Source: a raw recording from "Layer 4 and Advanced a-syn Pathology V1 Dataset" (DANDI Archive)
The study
Alpha-synuclein preformed fibrils, which seed Lewy-like aggregates, were injected into mouse primary visual cortex (V1), and neuronal calcium was imaged in vivo to follow layer 4 activity (3-6 months later) and activity at advanced pathology (another mouse line).

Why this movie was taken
It is one of many runs, visually stimulated or spontaneous, collected across mice and ages. Live Scnn1a-Cre:GCaMP8s mouse 1155, 3 months after injection; whether it received fibrils or was a control is not stated. "DG" is read as drifting gratings; stimulus times are not stored. Two-photon GCaMP8s, mainly in layer 4 excitatory neurons, brightens when they fire and does not label aggregates. Left: fluorescence, fixed contrast. Right: same field, dF/F above each pixel's 30th percentile in this clip, 0% (black) to +69% (white); fine speckle is noise, embossed edges are tissue motion. Raw rate 10 Hz, 4 frames averaged (0.4 s per movie frame), 150 frames, 0-59.6 s, from raw frames 898-1497 of 1500. Rigidly aligned (largest shift 5 px), smoothed; brief events are blurred and residual motion may remain. Spatial scale not recorded; view may be rotated or mirrored. The excerpt was not chosen for its content.

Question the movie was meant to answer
Which labelled neurons, if any, change fluorescence during the run, when, and are changes isolated or shared across the field?

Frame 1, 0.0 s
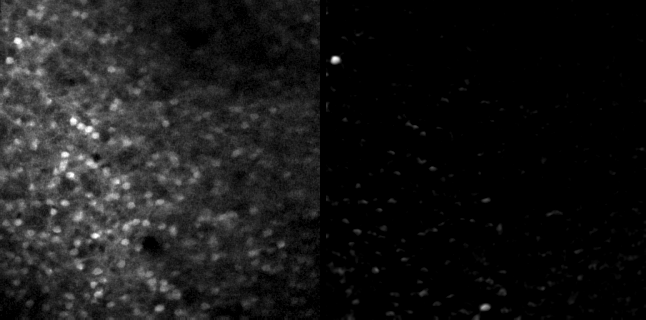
These are mainly layer 4 excitatory neurons of mouse visual cortex, the densely packed small round somata in a haze of labelled neurites. Layer 4 is a main target of visual thalamic input, which these cells integrate with local recurrent excitation and inhibition before passing signals to other layers. When a neuron spikes, calcium enters through voltage-gated channels, binds GCaMP8s and brightens the soma until the calcium is cleared. Unlabelled round gaps among the cells are probably blood vessels. Resting brightness is uneven across the tissue, which may reflect expression, depth or optical access as much as activity.

In other work, fibrils recruit endogenous alpha-synuclein into aggregates that can disturb synapses and firing. The run can test whether calcium events are isolated or shared, but this mouse's treatment is unknown and aggregates are not labelled.

At this moment the population is mostly quiet. One soma at the edge of the field has strongly raised calcium, consistent with recent spiking, and another far across the field is probably active too. The many faint crescents along cell borders fit slight tissue displacement better than firing. Activity therefore looks sparse, but one frame cannot tell an onset from a decay, or spontaneous from visually driven firing.

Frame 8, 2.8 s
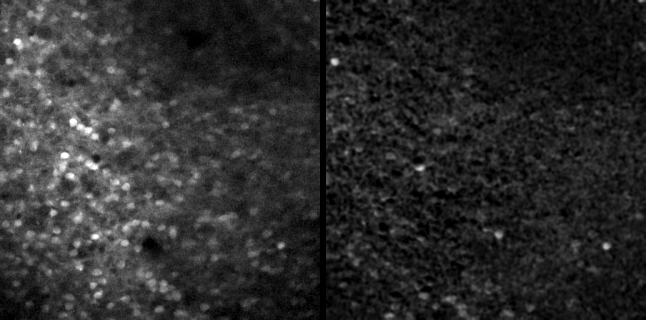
Single layer 4 neurons are firing at different times rather than as one population. The edge soma keeps its calcium high until about 2.0 s, then dims by 2.8 s. GCaMP8s signals from brief spiking usually fade within about a second in other work, so this neuron probably fired repeatedly and then slowed, letting pumps and exchangers clear calcium. The second soma active at the start fades by 1.6 s, which supports the earlier tentative call.

A third neuron, across the field, begins to brighten at 0.8 s, is strong at 1.6-2.0 s and then declines. Faint neighbours brighten beside it, perhaps through shared input, though their signals are weak. At 2.8 s two more somata brighten, but one has a dark border, so tissue displacement may contribute.

The neurite haze is also slightly higher at 2.8 s. That could be weak, widespread input or a shift in focus. The staggered timing does not show whether a stimulus drove these cells.

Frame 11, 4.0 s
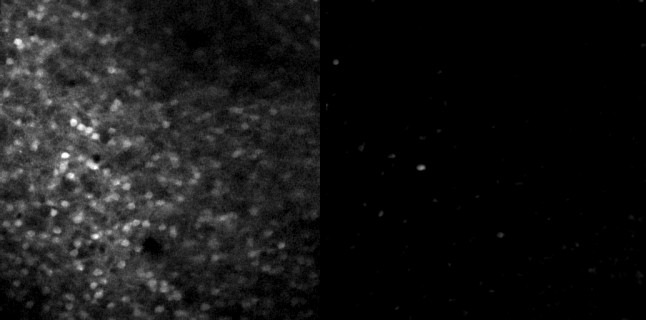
One layer 4 neuron, the soma beside a small unlabelled gap (probably a vessel), now dominates. Its calcium peaks at 3.2 s, stays high at 3.6 s and is falling by 4.0 s. Because the whole soma brightens and the dark border is gone, firing explains this better than the displacement suspected earlier. A second soma that began at 2.8 s holds through 3.2 s and then fades. Of the earlier active cells, one across the field is nearly back to baseline by 3.2 s, while the edge soma declines more gradually, perhaps because a few spikes continue. These offset time courses still look like separate bursts.

The shared change is a drop in the neurite haze at 3.6-4.0 s, when the mean signal falls by about a fifth across the whole field. It scales with each region's resting brightness, and the quiet cells keep their arrangement and gain no contrast, so waning common input, with less calcium in axons and dendrites, fits better than a return to focus; a change in illumination is not excluded. Cells now at or below baseline need not be silent, and part of each soma's decline may come from this drop.

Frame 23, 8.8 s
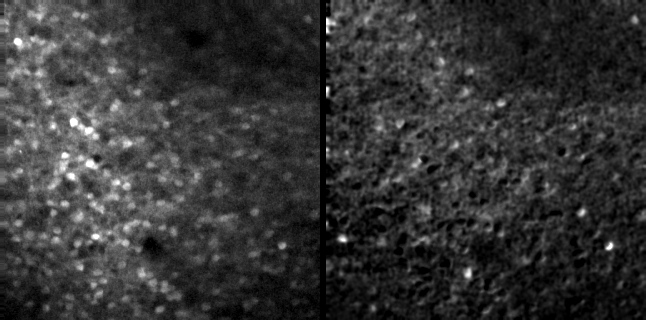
Separate layer 4 neurons keep taking turns firing. The soma that dominated at 4.0 s has lost most of its signal by 4.8 s, while a soma at the field edge, probably the one active at the start, brightens sharply and fades by 7.2 s, consistent with a renewed burst. A neuron beside the large unlabelled gap then brightens at 6.4 s and stays raised through 8.8 s, longer than a brief spike burst should last, so it probably fires repeatedly. Two widely separated somata join it by 8.0 s and persist, while two others active then soon fade. This overlap could reflect shared drive or chance.

The haze rises at 4.8 s, falls, and is strongest at 8.8 s. By then many cells are dark-edged and the pattern of quiet cells has begun to change, with some dimming and others coming into view, so a shift of the imaged depth probably explains several of the new faint somata. All four cells in the row of bright somata remain visible, so the shift is still partial. If the mouse moved, arousal could also have raised real activity, but I would not count the new faint somata as firing.

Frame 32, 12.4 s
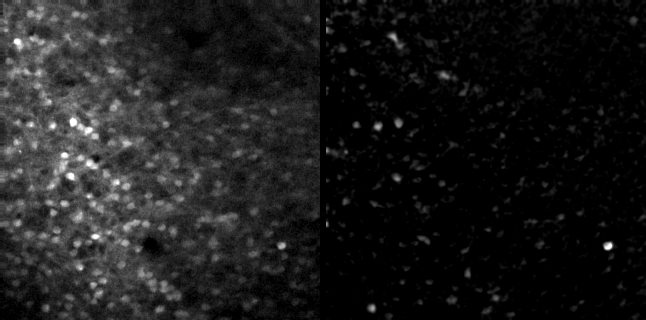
Separate layer 4 neurons keep firing on their own schedules, but three neighbours in a row now overlap. The middle one brightens by 9.6 s and stays raised. One flanking cell brightens with it, weakens at 10.4-11.2 s and returns by 12.0 s, when the other flanking cell is clearly bright too. Input shared by the three could align them late, but their unequal starts argue against a single common trigger.

The neuron beside the large unlabelled gap, bright since 6.4 s, is strongest at 11.2 s, when a neighbour below it also flares, and has lost about half its signal by 12.0 s, probably as repeated firing slowed. The far-edge soma dips at 11.2 s and recovers, so it probably fired again.

The brain sits at a displaced depth through this stretch: the pattern of quiet cells departs furthest from its usual form near 10.8 s and is only partly restored by 12.4 s. Some somata that look newly active have therefore probably just come into view. The haze stays high until 12.0 s, then collapses everywhere by 12.4 s, more abruptly than the depth recovers, so falling neurite calcium probably contributes as well as optics. Somata that stay bright through the collapse, including the row of three, are the most trustworthy activity.

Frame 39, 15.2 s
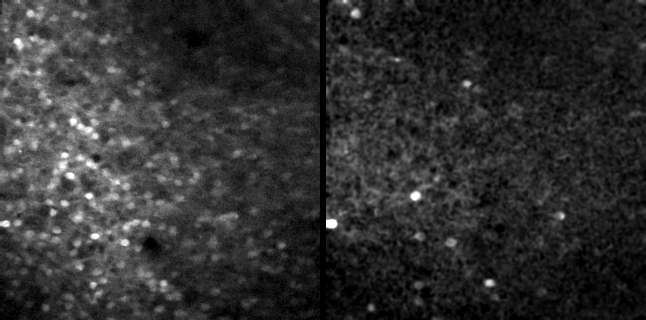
Activity passes to a different set of layer 4 neurons after a near-quiet spell. The row of three loses its signal by 13.2 s, too quickly to say more than that their firing probably slowed as the whole field darkened. The far-edge soma outlasts them, fading gradually through 13.6 s as calcium is cleared, and is near baseline by 15.2 s.

By 14.0 s a soma in the cluster beyond the large unlabelled gap is already strongly active, and it dims by 15.2 s. A central soma climbs from faint at 14.4 s to bright at 15.2 s, suggesting continued spiking. A cell cut by the field border rises over the same period, although tissue movement could also be bringing it into view.

The haze returns by 14.4 s and strengthens at 15.2 s, mostly where labelling is dense. The quiet cells keep their contrast, and the displaced depth is easing back rather than shifting further, so shared input raising neurite calcium is the likelier main cause and may help recruit these cells. The somata's unequal timing still argues against one synchronous burst.

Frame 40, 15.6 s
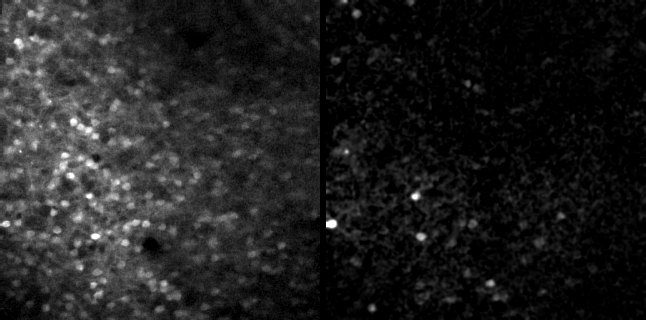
Three layer 4 neurons still carry high calcium as the shared signal falls away. The central soma and the cell cut by the field border stay bright at 15.6 s, each standing out from its surround at least as strongly as before, so continued firing, or calcium not yet cleared, explains them better than the haze does. For the border cell this weakens the displacement reading, though its position keeps some doubt. A soma just below the central one, faint at 15.2 s, is now clearly brighter despite the darker surround, so it has probably just fired. The active cell beyond the large unlabelled gap has dimmed, and the far soma toward the dim tissue has nearly faded.

A thin process runs from the central soma at 15.2 s and remains faintly at 15.6 s, probably a dendrite sharing its calcium rise.

The haze drops within 0.4 s everywhere, by about a tenth of the mean signal. The cells look crisper only because their surround darkens; their own contrast does not rise, as it should if the tissue had come back into focus. A brief fall in shared neurite calcium is therefore at least as likely as an optical change.

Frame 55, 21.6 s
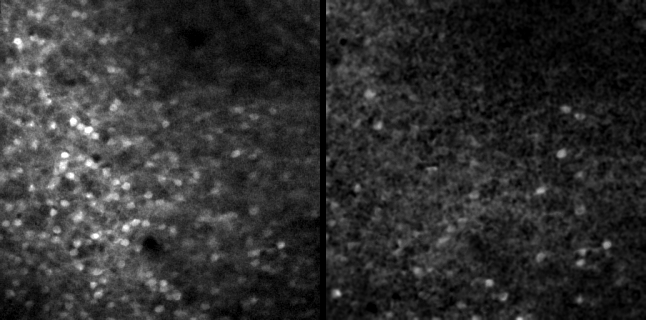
The layer 4 neurons that led at 15.6 s wind down slowly while activity moves to other cells. The central soma dims, flares modestly again at 17.2 s and is faint by 19.6 s. The border cell fades even more slowly and stays visible until about 20.8 s. Both outlast the decay expected after one brief burst, so they probably kept firing at falling rates, and the border cell's long decline supports real activity. The cell just below the central one loses its signal sooner.

Three somata toward the opposite side of the dense labelling brighten by 16.8-17.6 s. One of the lower pair then fades, while its partner stays raised to 21.6 s, so even neighbours do not share one time course.

After a quiet moment at 20.0 s, a soma in the sparsely bright tissue peaks at 20.8 s, and the cell beyond the large gap rises again. By 21.6 s several more scattered somata there are brighter. The haze climbs with them, strongly where labelling is dense and only weakly in the dimmest tissue, while the pattern of quiet cells stays stable. Shared input raising neurite calcium and recruiting these cells is therefore plausible, though an optical change is not excluded.

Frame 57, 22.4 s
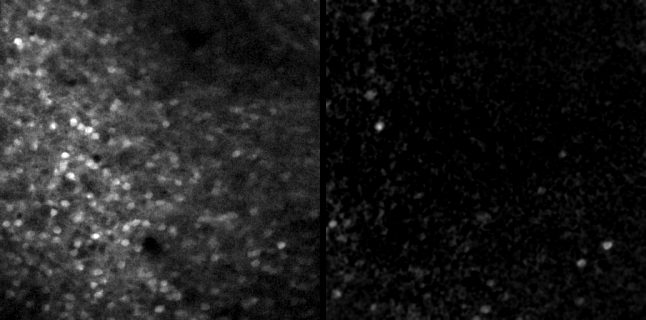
Only a few layer 4 neurons keep raised calcium as tissue movement and a field-wide drop strip away the rest. A soma in the dense labelling, still modestly raised at 21.6 s, brightens by 22.0 s and stays bright at 22.4 s while its surround darkens, so it has probably fired again. Beyond the large unlabelled gap, the soma that peaked at 20.8 s and then dipped strengthens again at 22.0 s and dims only slightly, consistent with renewed spiking or calcium not yet cleared. Its neighbour is faint at 22.0 s and distinct again at 22.4 s, which could be a new burst or a brief loss of focus.

The cell nearer the gap that rose with it at about 21 s is nearly back to baseline, probably because its firing stopped and calcium was cleared. Most of the scattered somata seen at 21.6 s fade with the haze, so if shared input recruited them it was brief.

At 22.0 s, parallel displaced cell edges cross the dense labelling, showing the brain moving. By 22.4 s the haze has fallen across the field, but the quiet cells gain no contrast as it goes. A return to focus does not explain the drop well by itself, and falling neurite calcium probably contributes.

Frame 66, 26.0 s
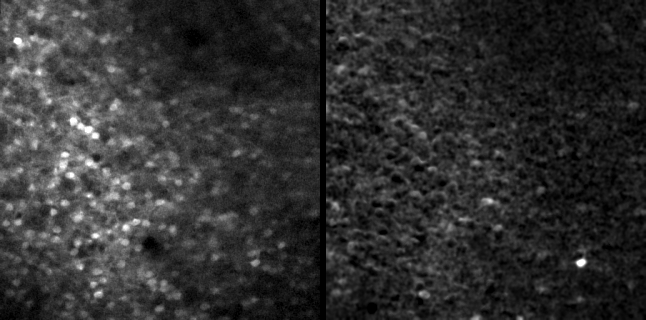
Layer 4 passes through its quietest spell so far, then one neuron fires strongly. The soma in the dense labelling that fired at 22.4 s dims steadily and is barely above baseline by 24.0 s, as expected when spiking stops and calcium is cleared. The pair beyond the large unlabelled gap loses its signal sooner. One soma toward the sparse tissue rises weakly at 23.6-24.0 s and is the main exception. The haze reaches its lowest level at 24.0-24.4 s. Earlier troughs came near 4, 16 and 20 s, so part of it may rise and fall about every 4 s, as repeated visual input would make it do; the stimulus times are unknown. In other V1 recordings, neuropil responds to moving gratings more reliably than nearby cell bodies (PMC5519560).

At 25.6 s the fainter member of that pair brightens slightly, and at 26.0 s it dominates the field while its partner stays dim. Its whole soma brightens, so firing explains it well and shared input to the pair looks less likely.

Haze returns from 25.2 s, and by 26.0 s bright-and-dark cell edges cross the dense labelling. The brain has probably moved, so the other faint somata are not reliable evidence of recruitment.

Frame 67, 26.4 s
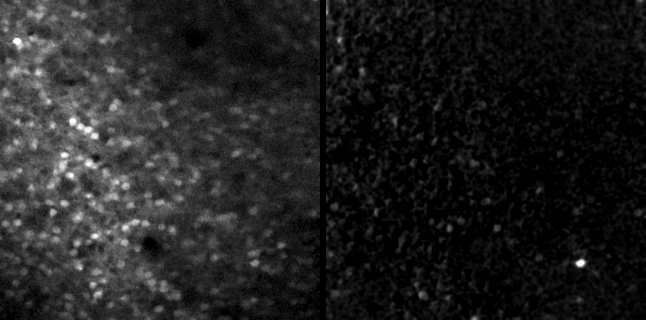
One layer 4 neuron keeps its calcium high while nearly everything around it falls back. The soma beyond the large unlabelled gap is about as bright as at 26.0 s, even though its surround has darkened, so its rise does not depend on the movement. Continued spiking, or calcium not yet cleared 0.4 s after a strong burst, would explain this equally well, and its partner still does not join.

The displaced cell edges across the dense labelling vanish together, as they should when brain tissue slides back to its earlier position. The haze falls sharply there but only partly in the dimmest tissue, and the quiet cells gain no contrast. Recovery from movement therefore explains the edges, while lower neurite calcium probably contributes to the haze. The brightest of the faint somata near the gap at 26.0 s largely disappears too, supporting the doubt about recruitment. A few whole somata persist weakly, including one near the gap and one cut by the field border; these may hold modest calcium, but are close to noise.

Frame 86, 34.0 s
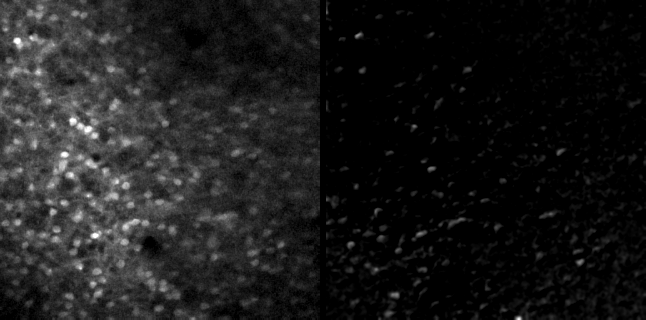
Two widely separated layer 4 neurons fire in repeated bouts, then the population's calcium falls. The soma beyond the large unlabelled gap dims through 28.8 s, brightens again from 29.6 s to 30.4 s and weakens afterward, with a smaller second rise near 33 s. A soma at the far edge of the dense labelling is high at 27.6 s, lower at 28.8 s and high again at 30.0-30.4 s. Each renewed rise probably reflects a fresh burst. Their rough alignment near 30 s, when several other somata also brighten, could be shared drive or chance. By 31.6 s most of these have faded, while a different soma low in the dense labelling dominates and then declines.

The haze at 31.6 s is concentrated in the dense labelling and spares the dimmest tissue. That fits shared neurite calcium better than the earlier field-wide rises did, although uneven focus remains possible.

By 32.8 s the haze has collapsed, and slivers on matching sides of many cells at 34.0 s indicate displaced tissue. They are not recruitment, and real weak activity would be hard to detect here.

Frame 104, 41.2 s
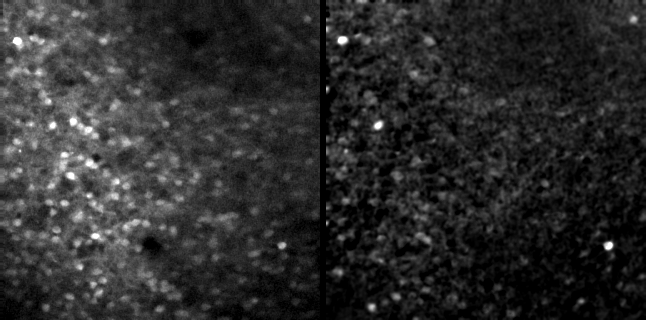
Layer 4 leaves its lull as a few scattered neurons start firing at different times. Almost no soma is active at 35.6-36.4 s, but by 37.6 s three in the dense labelling are bright. The two lower ones have mostly faded by 38.8 s, as after short bursts. The third, beside the row of bright somata, is still high at 41.2 s, longer than one brief burst should last, so it probably fires repeatedly. Its dip at 40.0 s coincides with smeared cells and may not be a pause.

Two widely separated somata then build up: one near the field edge is bright from 38.8 s, and beyond the large unlabelled gap the partner of the neuron that dominated at 26.0 s climbs from faint at 38.8 s to strong at 41.2 s. Continued spiking would explain this growth. Their overlap could be shared drive or chance.

The haze returns by 37.6 s and reaches the dimmest tissue, while displaced edges at 40.0 s show brain movement. From about 38 s the pattern of quiet cells also takes on the form it had near 11 s, so the imaged depth has shifted again and probably brings some cells into view, although common input or arousal could also raise neurite calcium. The faint somata do not establish wider recruitment.

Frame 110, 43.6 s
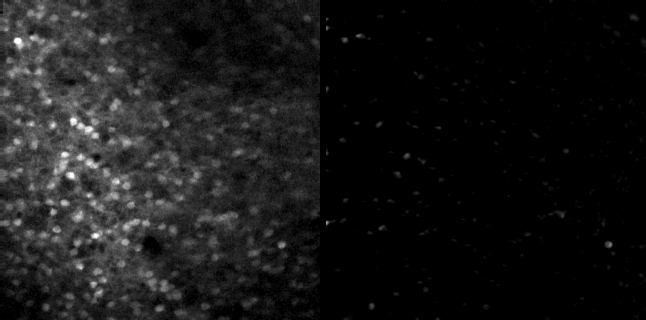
The three layer 4 neurons that had built up calcium now wind down in turn, and few others replace them. The soma near the field edge stays high through 42.0 s and has largely dimmed by 42.4 s. The one beside the row of bright somata fades more gradually through 43.2 s. The soma beyond the large unlabelled gap remains strong until 42.8 s and still holds modest calcium at 43.6 s, so its firing probably stopped last. Their unequal ends argue against a single shared shut-off, and the edge soma's fall comes while the haze is still rising, so it is not a product of the later collapse. A soma lower in the dense labelling, one of those that fired near 38 s, brightens again at 42.4 s and fades by 43.6 s, consistent with a short burst.

Displaced cell edges at 42.0 s show the brain moving. The haze then drops by about a fifth from 42.8 to 43.6 s, reaching the dimmest tissue. Over the same time the pattern of quiet cells drifts back part of the way toward its usual form, so returning depth may contribute. Their contrast falls rather than rises, however, which suggests that neurite calcium is also declining.

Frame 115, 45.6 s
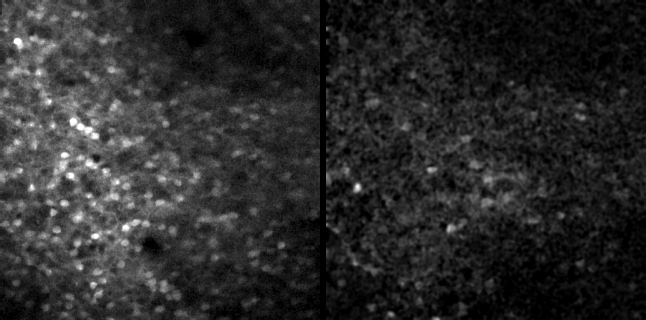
Layer 4 comes out of a brief lull, with neurite signal rising before a few neurons fire. Through 44.4 s the soma beyond the large unlabelled gap loses its remaining calcium, and almost nothing else is active. The haze then appears at 44.8 s and builds through 45.6 s. A soma toward the field edge in the dense labelling brightens by 45.2 s and is the strongest by 45.6 s, so it probably keeps spiking. Two others, one near the small gap and one beside the large gap, become distinct at 45.6 s, with weaker, blurred brightening where dense labelling gives way to sparse.

This haze grows in steps and is weaker in much of the dimmest tissue. Rising axonal and dendritic calcium from shared input is therefore plausible, and could help recruit these cells. Crescent-shaped edges at 44.8 s keep tissue movement or a focus change in play. A thin curved line near the field edge could be an active neurite or a displaced border.

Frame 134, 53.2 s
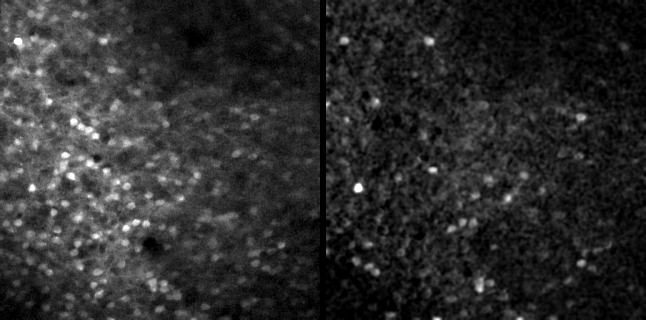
Layer 4 quietens, then enters its busiest spell so far, with many neurons firing on overlapping but unequal schedules. The edge-side soma in the dense labelling peaks at 46.0 s and loses more than half its signal by 48.0 s, so that burst ended. It rises again from 48.4 s and is strongest at 52.8-53.2 s, which probably means renewed, sustained spiking. The soma near the small gap also returns by 49.2 s, is strongest at 52.4 s and is falling by 53.2 s. Two cells cut by the field border are bright through much of the same stretch.

Three clustered somata low in the dense labelling jump together at 51.2 s, peak at about 52.4 s and weaken, although one of them had been raised since about 48.4 s. Three neighbours beside the large gap are distinct by 52.0-53.2 s, and an isolated soma toward the dim tissue is strong by 53.2 s. Local shared input could align each cluster, but their offset timing argues against one field-wide burst.

Displaced edges and haze at 49.6 s show brain movement, and arousal could have raised firing afterward. The quiet cells do not return to the displaced pattern seen near 11 and 41 s, so that depth shift does not explain this spell, though dark spots at 53.2 s leave some smaller shift possible.

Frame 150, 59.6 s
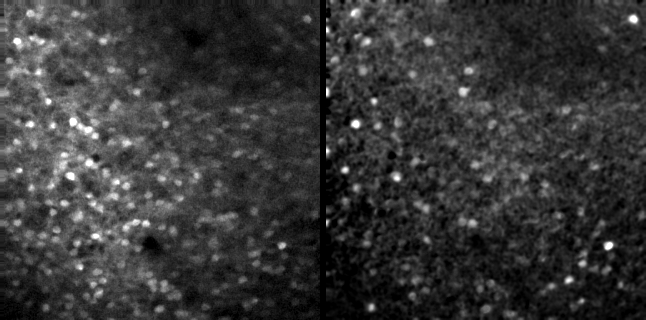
Layer 4 hands activity from one set of neurons to another, still without a population-wide burst. The edge-side soma in the dense labelling stays high through 57.6 s, so its firing was probably sustained, then loses most of its calcium by 59.6 s. A close neighbour builds from about 55 s and is strong by 57.2 s, and a second soma joins at 58.4 s. The soma near the small gap fades by 55.2 s. The three beside the large gap do not stay in step: the outer one peaks at 54.0 s and again at 56.8 s, while another climbs to its peak at 57.6 s, so shared input can be only part of their drive. In the sparse tissue, two neighbours peak in turn, at about 54 and 55.2 s, before different cells beyond the gap become active.

Displaced edges at 58.4 s show brain movement. At 59.6 s haze reaches the dimmest tissue, one cell in the row of bright somata has dimmed, and the quiet cells shift toward the displaced pattern of 11 and 41 s, so a depth change probably exposes some newly bright somata, including the one in the dimmest corner, which also appeared in those earlier stretches. The clip ends too soon to test them. Overall, separate bouts with local overlap are the firmest finding; their cause remains unknown.

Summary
Layer 4 excitatory neurons combine thalamic input with local excitation and inhibition; when they spike, calcium enters and GCaMP8s brightens until the calcium is cleared. Over this minute, small, changing sets of neurons carry the activity. One strongly active soma at the field edge dominates at 0.0 s. Single cells then take turns until three neighbours overlap by 12.4 s. After a lull, other cells build up calcium at 15.2 s. Activity nearly stops around 24 s, one of a pair of neurons beyond the large unlabelled gap dominates at 26.0 s, and scattered bouts follow to about 31.6 s. A second lull is deepest near 36 s. Three separated somata, including the other member of that pair, are high at 41.2 s and wind down in turn. The busiest spell runs from about 50 s to the end. Many bouts outlast one brief burst, so those neurons probably fire repeatedly. The neurite haze rises and falls by up to a fifth across the field, partly in a rhythm of about 4 s. The imaged depth shifts near 9-14 s, 38-44 s and at the end, so cells that appear only then are doubtful.

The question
The movie answers this partly. It clearly shows labelled neurons changing at different times: the edge soma at 0.0 s, a row of three plus distant cells at 12.4 s, a few somata at 22.4 s and separated somata at 41.2 s. Most trustworthy events are isolated or only partly overlapping, with local clusters at 12.4 s and 51-54 s. No synchronous burst of somata fills the field. The haze is the shared change. It scales with local brightness, its 4 s rhythm is in step in all four quarters of the field, and quiet cells gain no contrast when it drops, so shared neurite calcium explains part of it better than focus does. Four other grating runs in this dataset show the same period and a spontaneous run from this mouse does not, which suggests visual drive. Without stimulus times this is an inference, and the movie cannot show any fibril effect.

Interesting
1. A few neurons recur. One soma in the dense labelling and one beyond the large gap are both bright at 12.4, 22.4 and 41.2 s. The depth was displaced at the first and last of these but not at 22.4 s, so depth alone does not explain it. They could share input or simply be very active. Recurrence is fairly sure; coupling is a guess. Correlations in the full run, compared with time-shuffled traces, would test it.

2. Neighbours regroup. The row of three overlaps at 12.4 s, its middle and outer cells fire together at 16.8-18.4 s, and only the middle one is prominent at 22.4 and 41.2 s; by 59.6 s the outer cell outshines it. Input may be partly shared, with different tuning or thresholds. Confidence is moderate, because depth shifts overlap some of these times. Repeated gratings with logged stimulus times would test this.

3. The haze has a rhythm of about 4 s, with about 3.5% of the signal on either side of the mean. Other V1 work finds neuropil responses to moving gratings that are more reliable than those of somata, and neuropil fluctuations coherent over at least 200 micrometres (PMC5519560). Repeated gratings could drive it here. The rhythm is fairly sure, its cause is not, and movement or arousal probably adds slower changes. Aligning haze to stimulus times, with a blank-screen run and a calcium-independent second fluorophore, would separate them.

